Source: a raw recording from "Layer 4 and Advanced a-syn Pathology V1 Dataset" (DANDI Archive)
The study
Alpha-synuclein preformed fibrils, which seed Lewy-like aggregates, were injected into mouse primary visual cortex (V1). Neuronal calcium was then imaged there in live mice, in layer 4 at 3-6 months and in another mouse line at a later stage.

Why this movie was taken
It is one of many recordings in the collection, a spontaneous activity run in Scnn1a-Cre:GCaMP8s mouse 1270, 6 months after injection. The file does not say whether this mouse got fibrils or was a control. GCaMP8s, targeted mainly to layer 4 excitatory neurons, brightens when they fire; it does not label aggregates. Two-photon imaging of one plane at 10 Hz. Left: fluorescence, fixed contrast, gamma 0.8. Right: same field, rise above each pixel's 30th percentile in this clip (dF/F), black 0% to white +46%, with extra smoothing and dim pixels damped; fine speckle is noise, embossed edges are tissue motion. The clip is an excerpt (raw frames 1352-1951 of 3000), 4 raw frames averaged per frame, 0.4 s apart, 0 to 59.6 s. Rigid alignment found no shift; bleaching is not corrected. Scale not recorded; the view may be rotated or mirrored. Nobody chose the clip for its content, so it may be uneventful.

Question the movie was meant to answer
What spontaneous calcium activity, if any, occurs in this field, where and when, and is it isolated or shared between cells?

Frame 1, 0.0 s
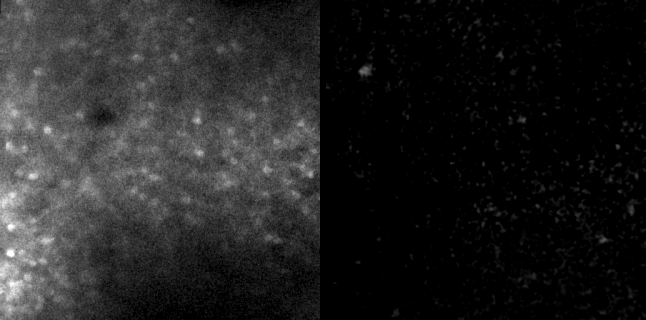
Layer 4 excitatory neurons of the primary visual cortex normally receive thalamic input, excite one another and pass activity to layer 2/3, while local inhibition keeps their firing sparse. Here many of them carry GCaMP8s: spikes open voltage-gated calcium channels, calcium binds the sensor, and the soma brightens quickly and then fades, so fluorescence follows recent firing. Small bright cell bodies sit in a haze of labelled neurites and out-of-focus cells, densest along one edge of the field. The round dark gap among them is probably a blood vessel, and the broad dim areas could reflect vessel shadow or uneven expression.

The recording asks whether these neurons fire spontaneously, alone or together. Seeded alpha-synuclein is thought to disturb synapses and excitability, but this mouse's treatment is unknown and aggregates are unlabelled, so neither can be read from brightness.

At this moment the population is largely quiet. One compact, roughly soma-sized patch on the far side of the vessel-like gap from the dim lower cortex stands above its own baseline, probably one neuron with raised calcium. Elsewhere, including the close-up, the faint scattered specks look like noise, with no sign of a shared event. Bright resting cells need not be active; they may simply hold more sensor.

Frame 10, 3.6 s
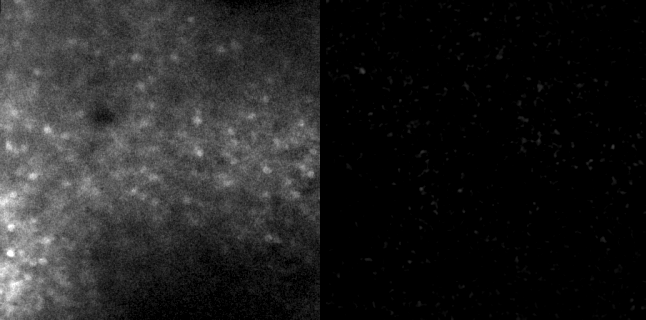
A few neurons fire briefly while most of the labelled population stays quiet. The soma beyond the vessel-like gap peaks at 0.4 s, then fades to near baseline by 3.2-3.6 s, which supports reading it as a neuron rather than noise. On the opposite side of the field, a second soma flares by 0.8 s, clearly visible in the fluorescence itself, and is almost back to baseline by 2.4 s. A nearby soma bordering the dim cortex gives a weaker rise at 1.6-2.0 s.

The fast rise and slower fall fit calcium entering during spikes, probably short bursts, then being pumped out as it leaves the sensor. The first two transients overlap but lie far apart, and most cells between them do not join; chance overlap or weak common input could both explain this.

The signal between the cells falls meanwhile: by 2.4 s the whole field is about 10% below its usual level, and it stays low to 3.2 s. The ratio view hides this because it starts at baseline. A lull in the firing that feeds axons and dendrites would do this, though a slight change of depth or excitation light could too.

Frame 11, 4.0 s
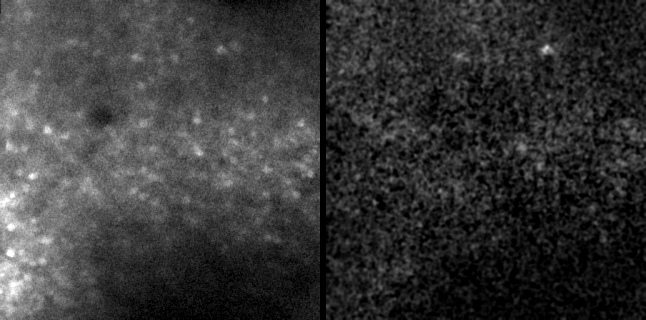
The labelled network shifts abruptly, within 0.4 s, from about 5% below its usual level to about 7% above it, the first candidate here for a shared event. The increase is spread across the haze between cell bodies rather than concentrated in somata, as expected if many axons and dendrites gained a little calcium together, for example from common thalamic or recurrent cortical input. Strong signal from axons and dendrites is a known feature of this sensor family in densely labelled tissue (PMC10060165). Tissue movement is not evident: the cells stay in place and resting somata keep their contrast as the haze brightens. A brief change in excitation light remains possible for a rise this sudden, and whether it lasts and decays like a calcium transient will help separate these.

One soma, well away from the vessel-like gap, stands out above this background and brightens in the fluorescence too, so it probably fired. A weaker, streaky patch between it and the gap could be another neuron. Most somata show no distinct transient, so synchronous firing is not established.

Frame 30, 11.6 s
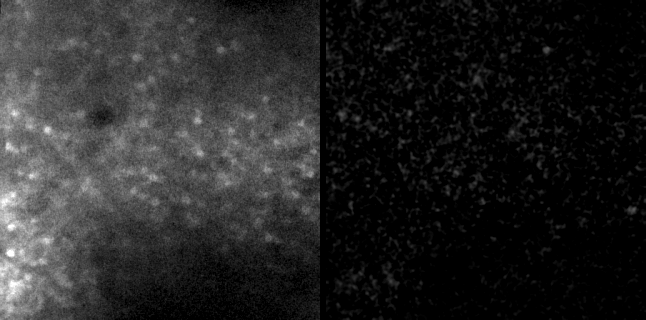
One neuron fires repeatedly while the network shows only brief, weak shared rises. The soma that stood out at 4.0 s brightens again at 4.8 s, weakens at 5.2 s, peaks at 6.0 s, is near baseline by 8.0 s and is faintly raised again at 9.2-11.6 s. This recurrence in one compact spot supports separate spike bursts in a single cell. Two somata bordering the dim cortex, the pair active in the first two seconds, rise with it at 5.6-6.4 s, and the one nearer the opposite edge fires again at 11.2 s. At 9.6 s two cells flare together with little haze, one in the densest region and one on the vessel side of it, so local overlap does not require a field-wide event.

The diffuse rise of 4.0 s collapses within 0.4 s and returns weakly at 4.8 s. A one-sided rise at 7.6 s favours the densest region and the cortex beyond the gap, and a broader one at 10.0-10.4 s has subsided by 10.8-11.6 s. A rise that reaches one part of the field more than another fits local neuropil input better than uniform flicker. Clear somatic activity remains sparse and staggered, with synchrony unproven.

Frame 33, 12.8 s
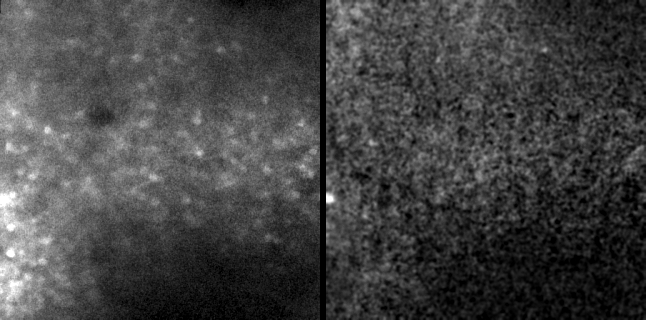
The labelled network enters its strongest field-wide rise so far. It starts weakly in the densely populated band at 12.0 s, spreads through most of the field by 12.4 s and is stronger still at 12.8 s, about 12% above baseline. This build-up over about a second makes one-frame flicker unlikely and fits many axons and dendrites gaining calcium under shared thalamic or recurrent drive, perhaps with a change in arousal, which is not measured here. Resting somata keep their contrast as the haze brightens, and the tissue moves by only a tiny fraction of a cell width, so loss of focus is a weak explanation. The rise is largest on the side away from the dim cortex, so the drive may not reach all parts equally.

One probable neuron at the outer edge of the densest region begins rising at 12.4 s and flares by 12.8 s, bright in fluorescence too, as a spike burst would produce; so little movement makes a cell sliding into view unlikely. A weaker compact spot appears between it and the vessel-like gap. Most somata still show no distinct transient, so the shared signal is diffuse rather than demonstrated synchronous firing.

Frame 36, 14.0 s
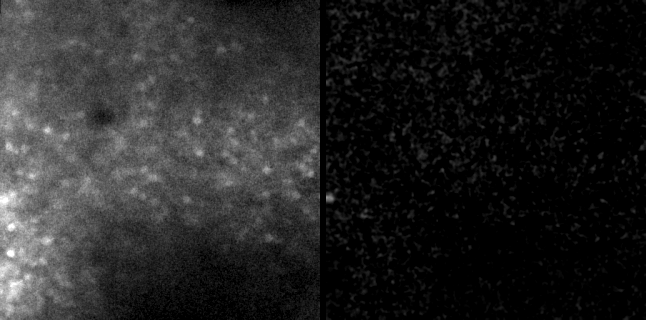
The field-wide rise holds a brief plateau and then collapses, returning the labelled network to near baseline. The diffuse signal stays high at 12.8-13.2 s, is clearly weaker at 13.6 s and has mostly gone by 14.0 s, so the whole episode lasts about two seconds. Shared drive to axons and dendrites that builds, ends and lets calcium be cleared would give this course, since GCaMP8s decays fast enough to follow it.

A focal shift gains little support. Resting somata are no blurrier while the haze is high, and their contrast falls slightly, rather than recovering, as it disappears. A few patches stay near or just below their own baseline throughout; they may be structures that did not share the calcium rise, or very local displacement.

The probable neuron at the outer edge of the densest region fades from its 12.8 s flare but remains faintly raised at 14.0 s, outlasting the haze. That fits its own spike-driven calcium decaying. The weaker spot near it does not persist.

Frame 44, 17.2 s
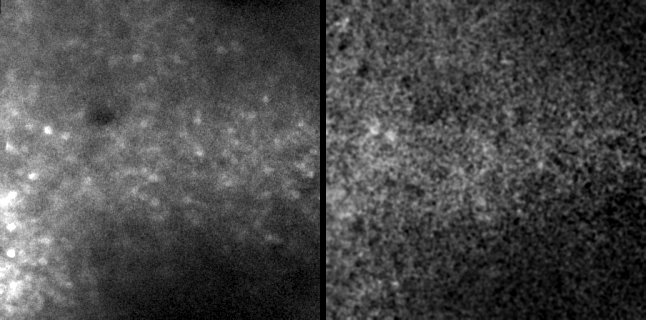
The network gives two short diffuse rises, dips, and then rises strongly across the field within 0.4 s. The first, at 14.8 s, has gone by 15.2 s. The probable neuron at the outer edge of the densest region brightens with it and stays raised at 15.2-15.6 s, after that haze has ended, so it probably fired its own burst; it fades by 16.8 s.

At 15.6 s a second weak rise coincides with two compact spots at the opposite edge, and it has largely subsided by 16.0 s. The field falls about 5% below its usual level at 16.4 s. By 16.8 s a neuron beyond the central cells flares, and a soma between the vessel-like gap and the densest region is also raised. Both precede the strong haze, so they did not need it to fire. The second soma's neighbour joins at 17.2 s, clearly brighter in fluorescence.

Shared neuropil input could drive the last rise, which reaches about 14%. Resting somata keep their contrast and position, so a focal shift or a general increase in light is hard to reconcile with it. Among somata, only the local pair clearly joins at 17.2 s.

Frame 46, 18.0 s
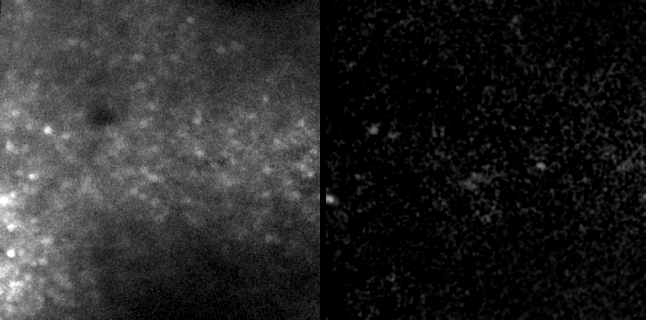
Several neurons show raised calcium together as the field-wide rise collapses, making this the best candidate so far for shared somatic activity. At 17.6 s the haze is clearly weaker, yet one of the pair near the vessel-like gap has become brighter while its neighbour fades. A soma closer to the densest region, the probable neuron at that region's outer edge and a cell bordering the dim cortex also stand out. Brief common excitation recruiting only a subset of cells would fit. Resting somata gain no contrast at this moment, so the active cells are not simply coming back into focus.

By 18.0 s the haze has gone, much faster than it would if every cell were still firing. The outer-edge neuron remains clearly raised and the pair only faintly so, consistent with decaying somatic calcium or a few later spikes. The neuron beyond the central cells that flared at 16.8 s is weakly raised too. The haze fell by about 9% without resting somata losing contrast, so a fall in excitation light is an unlikely cause.

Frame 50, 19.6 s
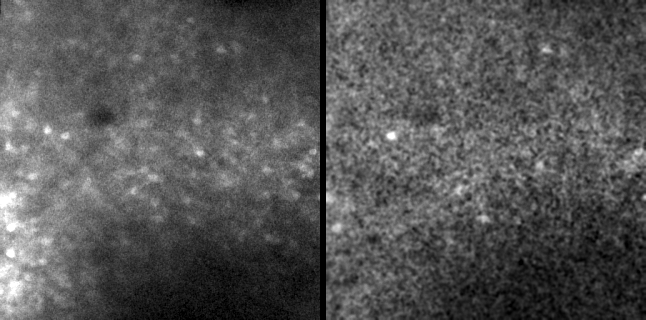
The network builds another field-wide rise, this time gradually: it is near baseline at 18.0 s, faint at 18.4 s, and stronger at each step to 19.6 s. Such a ramp fits axons and dendrites gaining calcium under growing shared drive better than a momentary illumination flicker. The rise is weaker in the vessel-like gap and dim cortex, but damping of dim pixels could produce that too.

The neuron beyond the central cells flares at 18.8 s, before the haze peaks, then fades, so it probably fired its own burst. In the pair near the gap, one cell is modestly raised through 18.8 s, while its neighbour rises at 19.2 s and is sharply bright in fluorescence by 19.6 s. This suggests staggered firing, although one of the pair also gained as the other faded at 17.2-17.6 s, so a depth shift swapping which cell is in focus is possible.

At 19.6 s a few scattered somata stand out weakly, including one far from the dim cortex and one bordering it. Most do not, so somatic participation remains sparse.

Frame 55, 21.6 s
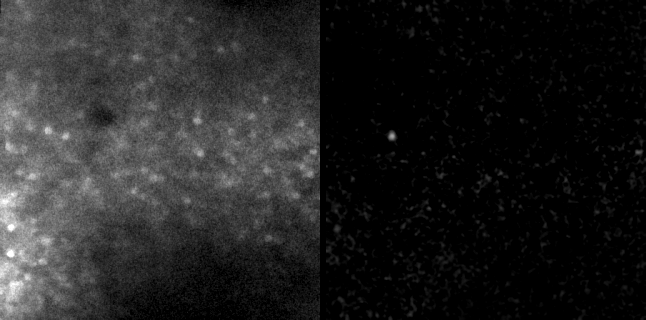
The network's shared rise peaks at 20.0 s, about 23% above baseline, and then subsides unevenly while one neuron keeps firing. The haze strengthens most in the cell-rich band, and at 20.4 s it remains strongest among the central cells, which favours neuropil calcium driven by local recurrent or thalamic input. A weaker field-wide rise persists through 20.8-21.2 s, then vanishes within 0.4 s, ending slightly below baseline. The tissue jumps sideways at the peak, by less than a tenth of a cell width, and has returned by 21.6 s, as if the animal moved during the event. Resting somata do not sharpen as the haze ends; they dim slightly, so refocusing is a weak explanation, though some general dimming may add to the abrupt fall.

The active member of the pair near the vessel-like gap dips at 20.4 s, flares again at 20.8 s and is still raised at 21.6 s. Its persistence without its neighbour supports its own repeated bursts.

Other cells take part briefly: the one far from the dim cortex peaks at 20.0 s, two central spots appear at 20.4 s, and the cell at the opposite edge flares at 20.4-20.8 s. Somatic firing looks staggered within the shared episode.

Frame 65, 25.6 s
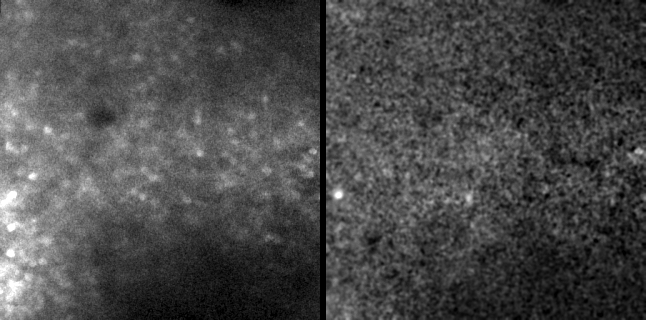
The network falls almost silent, then enters another strong field-wide rise. At 22.0 s the field is about 7% below its usual level. The active cell of the pair near the vessel-like gap is nearly at baseline by 22.4 s, as expected once its burst stops and calcium is cleared. It is faintly raised again at 22.8 s during a weak diffuse rise, so it may have fired a little under shared input. That haze has mostly subsided by 23.6 s, returns weakly at 24.8 s, grows at 25.2 s and reaches about 14% by 25.6 s.

A soma in the densest region, near the field border, begins rising at 25.2 s and flares at 25.6 s, bright in fluorescence too, so it probably fired a burst. Weaker spots appear beside the dim cortex and at the opposite edge. Recurrent or thalamic drive to neuropil could recruit these few cells. The tissue stays still and resting somata keep their contrast as the haze grows, so a focal shift is not needed; most somata show no distinct transient.

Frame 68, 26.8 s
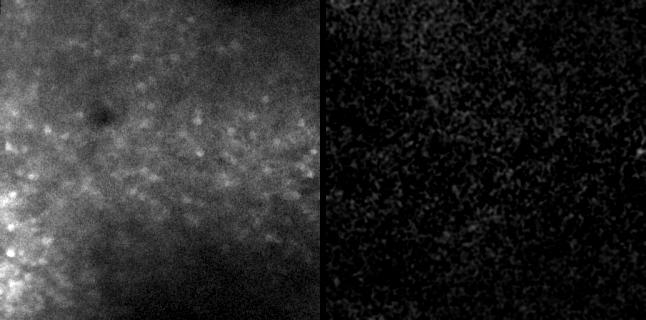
The shared rise subsides, and the neurons that brightened with it fall silent one after another. The haze steps down at 26.0, 26.4 and 26.8 s, and at 26.0 s it lingers on the side away from the dim cortex and toward the densest region. A graded, uneven decay over about a second fits neuropil clearing calcium as common drive ends, and is harder to explain by a uniform illumination change. Resting somata do not sharpen as it goes, so a return to focus adds little.

The soma that flared in the densest region is much weaker by 26.0 s and gone by 26.4 s, as expected after a short burst with GCaMP8s's fast decay. The spot beside the dim cortex has already gone by 26.0 s, when a neighbour of the flaring cell rises weakly for a single frame. The cell at the opposite edge is strongest at 26.0 s, as the haze falls, and remains faintly raised at 26.8 s. It probably fired slightly later, so participation again looks sparse and staggered.

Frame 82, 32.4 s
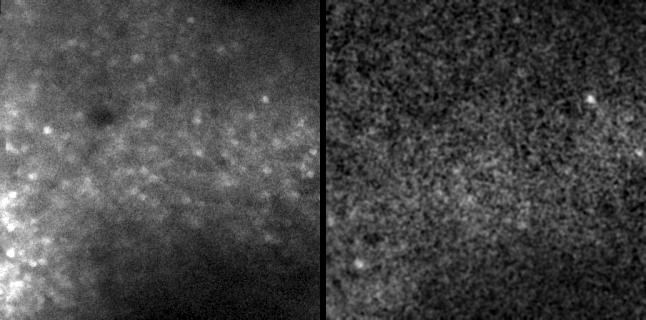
One neuron fires while the network is near baseline, before new shared rises begin. At 28.8 s, a soma on the far side of the central cells from the dim cortex is clearly raised with almost no haze around it. It stays raised at 29.6-30.0 s and is gone by 30.4 s. A spike burst that began independently of the shared episodes fits this well.

The haze is up by 29.6 s, strongest away from the dim cortex, leans toward the densest region at 30.4 s, falls to baseline by 31.2 s and then climbs again to about 12% at 32.4 s, now strongest in the cell-rich band and the dim side. This changing distribution favours neuropil calcium over uniform illumination change, although tilting tissue could also redistribute it.

A soma in the densest region begins first, at 31.2 s, while most of the haze is gone. A different neuron, toward the opposite edge, is rising at 31.6 s and peaks in fluorescence at 32.0 s, when one of the pair near the vessel-like gap flares as well. The opposite-edge cell is raised at 30.4 and 32.4 s, so it probably fires repeatedly. Distant cells thus overlap in sequence, but most labelled neurons do not join.

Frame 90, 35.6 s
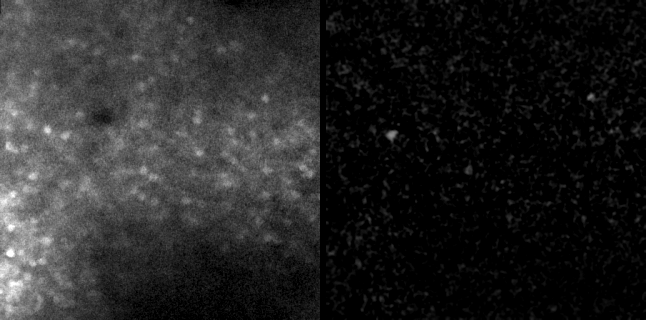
Individual neurons keep firing as the shared rise drops out and returns, so somatic activity is only loosely tied to it. The haze peaks at 32.8 s, when a soma far from the dim cortex flares, and the opposite-edge cell is raised at the same moment. The first is near baseline by 33.6 s, a short burst like those seen earlier. By 33.6 s the haze has also collapsed, yet the densest-region soma stays weakly raised through 34.4 s, probably from a few further spikes.

The neuron toward the opposite edge nearly reaches baseline at 34.0 s, then rises at 34.4 s, with a small diffuse rise, and remains raised to 35.2 s, which suggests repeated bursts. One cell near the vessel-like gap, of the earlier pair, flares in fluorescence at 35.2 s while its bright neighbour does not. It remains raised at 35.6 s after the haze vanishes, as expected for its own decaying calcium.

The 35.2 s haze is strongest away from the dim cortex, as regional neuropil drive would produce. It falls within 0.4 s while resting somata keep their contrast, so a drop in excitation light or loss of focus is a weak explanation.

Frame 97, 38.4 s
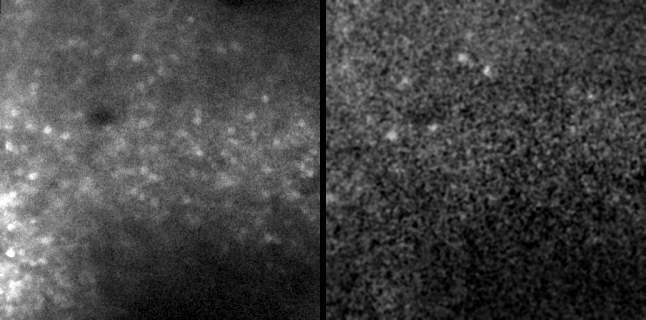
A cluster of neurons on the far side of the cortex from its dim part fires within one new shared rise, the clearest local co-activity so far. The vessel-side cell raised at 35.6 s fades through 36.4 s and is near baseline by 36.8 s, as expected when a burst ends. A weak haze at 36.4 s lasts only one frame, and the network is quiet again at 37.6 s, when a cell toward the opposite edge is raised.

The haze then jumps by 38.0 s as one soma flares, bright in fluorescence too. By 38.4 s that soma is weaker, its neighbour has flared, and the vessel-side cell and another below the gap are raised. This staggering suggests shared excitation recruiting cells at slightly different times, and is hard to get from one focal shift.

The haze is strongest away from the dim cortex yet weak in the bright, densest region, so damping of dim pixels cannot explain it all. Regional neuropil drive could, but tilting tissue remains possible.

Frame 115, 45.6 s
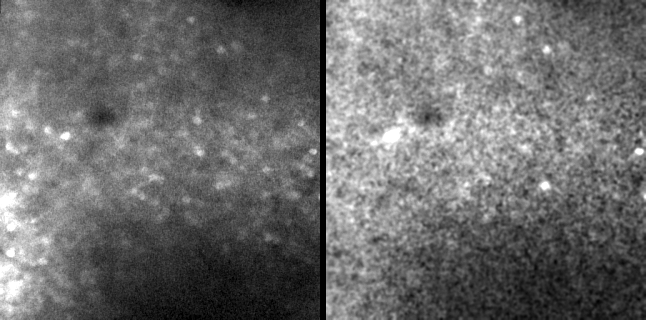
One neuron sustains its own firing through a train of shared rises, and then several distant cells join it in the strongest one so far. The vessel-side cell has flared by 38.8 s and stays raised throughout, clearly in fluorescence too. The network around it is not quiet: the haze drops at 39.2 s, returns to about 15% at 40.0 s and again at 41.2 s, reaches 12% at 42.8-43.2 s, and falls to about 5% in between. The cell often strengthens with these rises, yet it stays active in the gaps at 40.4-40.8 and 42.0 s and weakens at 42.8 s just as the haze grows. GCaMP8s decays too fast for one burst to last this long, so it probably spiked repeatedly, partly under shared drive.

The haze climbs from 44.0 s to about 20% at 44.8 s and 27% at 45.6 s. Five or six cells are already raised at 44.8-45.2 s: two far from the dim cortex, one among the cells bordering it, one at the opposite edge from 45.2 s, and the vessel-side cell with a small patch beside it. This is staggered recruitment of a sparse subset, as shared excitation would produce. The vessel-side signal looks enlarged at 45.6 s, probably because adjacent cells or processes are active with it; resting somata gain contrast rather than blurring.

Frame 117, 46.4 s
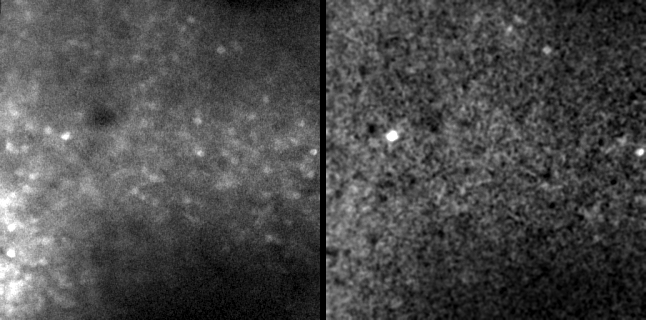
The shared rise falls to about half its peak over 0.8 s, while two widely separated neurons keep high calcium. The haze goes from about 27% to 19% at 46.0 s and 14% at 46.4 s, still as high as most earlier peaks, as expected if common drive to neuropil weakens without stopping.

The vessel-side cell stays strongly raised throughout, as does the cell at the opposite edge, which is at its brightest at 46.0 s. Their strength while the haze drops argues that they are still spiking, or have only just stopped, rather than merely reflecting the shared signal. The other recruits drop out at different rates: one cell far from the dim cortex is gone by 46.0 s and another fades more slowly, while the cell bordering the dim cortex is weak at 46.0 s and gone by 46.4 s. A further cell near the opposite edge appears at 46.0 s only. Differences in burst length would produce this.

The vessel-side signal becomes compact as the haze falls, so its earlier enlargement was probably brief neighbouring activity. Its bright neighbour is back near its resting level by 46.4 s and so looks dark against the raised haze. The tissue has meanwhile slid sideways by a few hundredths of a cell width, so movement may add to that.

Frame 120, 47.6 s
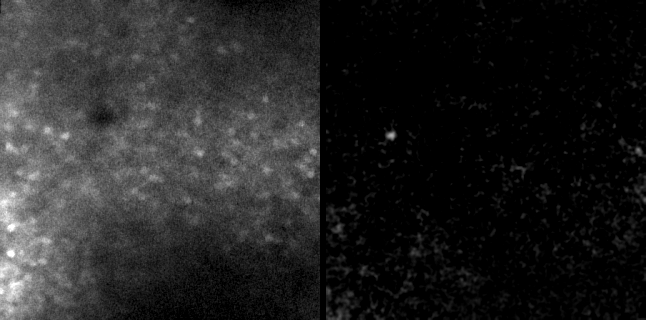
The two neurons that outlasted the peak of the shared rise now wind down, and the network drops to near baseline. The opposite-edge cell weakens by 46.8 s and is almost gone by 47.6 s. The vessel-side cell stays raised until 47.2 s and is only modestly raised at 47.6 s, so it probably spiked longer before calcium clearance took over. The last cell far from the dim cortex has nearly faded by 46.8 s.

A field-wide signal of about 11% persists through 47.2 s and then vanishes within 0.4 s, leaving the field slightly below its usual level. Neuropil clearing calcium need not stop so abruptly everywhere. Resting somata lose contrast in the same step, about half as much in proportion, so a general dimming or a small change of depth probably contributes alongside the end of neuropil activity. They do not sharpen, which argues against a simple return to focus. The vessel-side cell's neighbour dims with them, so some of the active cell's apparent decline could also be of this kind.

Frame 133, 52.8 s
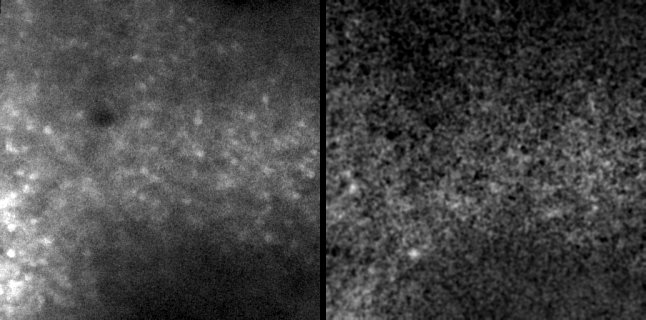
The network falls silent, then gives a series of brief shared rises that end in a broader one. The vessel-side cell is only faintly raised at 48.4 s and near baseline by 50.4 s, so its long run of firing has probably ended.

At 49.2 s a field-wide haze accompanies a flare in the neuron toward the opposite edge that fired repeatedly earlier, bright in fluorescence too, and a weaker rise in a cell bordering the dim cortex. All have subsided by 50.4 s, as short bursts would. Single-frame rises follow at 50.8 and 51.6 s. A cell in the densest region brightens with the first and stays raised through 52.0 s while the haze comes and goes, so it probably kept firing on its own.

By 52.0-52.4 s the haze is confined to the dim-cortex side, about 10% up there, while the cortex on the far side is at or just below baseline; by 52.8 s it has spread through the cell-rich band and weakly across the field. Meanwhile the bordering cell is raised again and another cell in the densest region joins. This gradual, one-sided spread and changing cast fit common drive recruiting few neurons. A slow sideways creep of the tissue since about 49 s means tilt could contribute to the one-sidedness.

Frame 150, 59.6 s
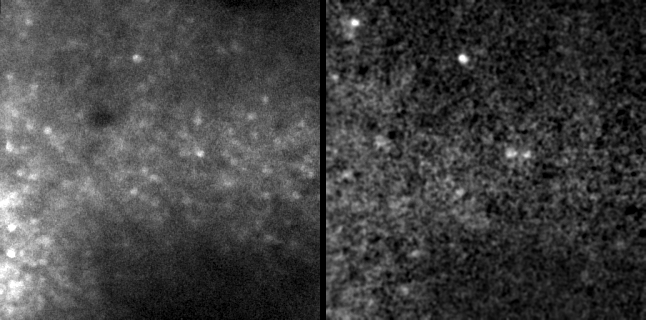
The network nearly falls silent, then enters another shared rise in which distant neurons fire in sequence. At 53.2 s the haze still lingers on the dim-cortex side while two cells bordering that cortex flare. By 54.0 s it has gone, yet one of them stays raised; it strengthens again by 55.6 s, is strongest at 56.4-56.8 s and is fading at 59.6 s, probably after repeated spikes. The haze is back by 54.8 s and stays near 10-13% to 58.0 s, with a soma in the densest region brightest at 57.2-58.0 s. As it weakens, two somata far from the dim cortex take over: one flares at 58.0-58.4 s, the other is weakly raised then and brightest at 59.6 s, clear in fluorescence too. Two adjacent central cells end the clip raised together, one of them active since about 55.6 s, perhaps through local shared input.

This staggered turnover suggests common drive recruiting a sparse, changing subset. The haze is stronger in the cell-rich band, and its border recurs at the same place from frame to frame, as a layout of labelled tissue would give. A small sideways creep of the tissue and a dark spot beside the vessel-side cell show that some movement persists. Isolated somatic firing is well supported, and partial overlap too, but network-wide synchrony is not shown.

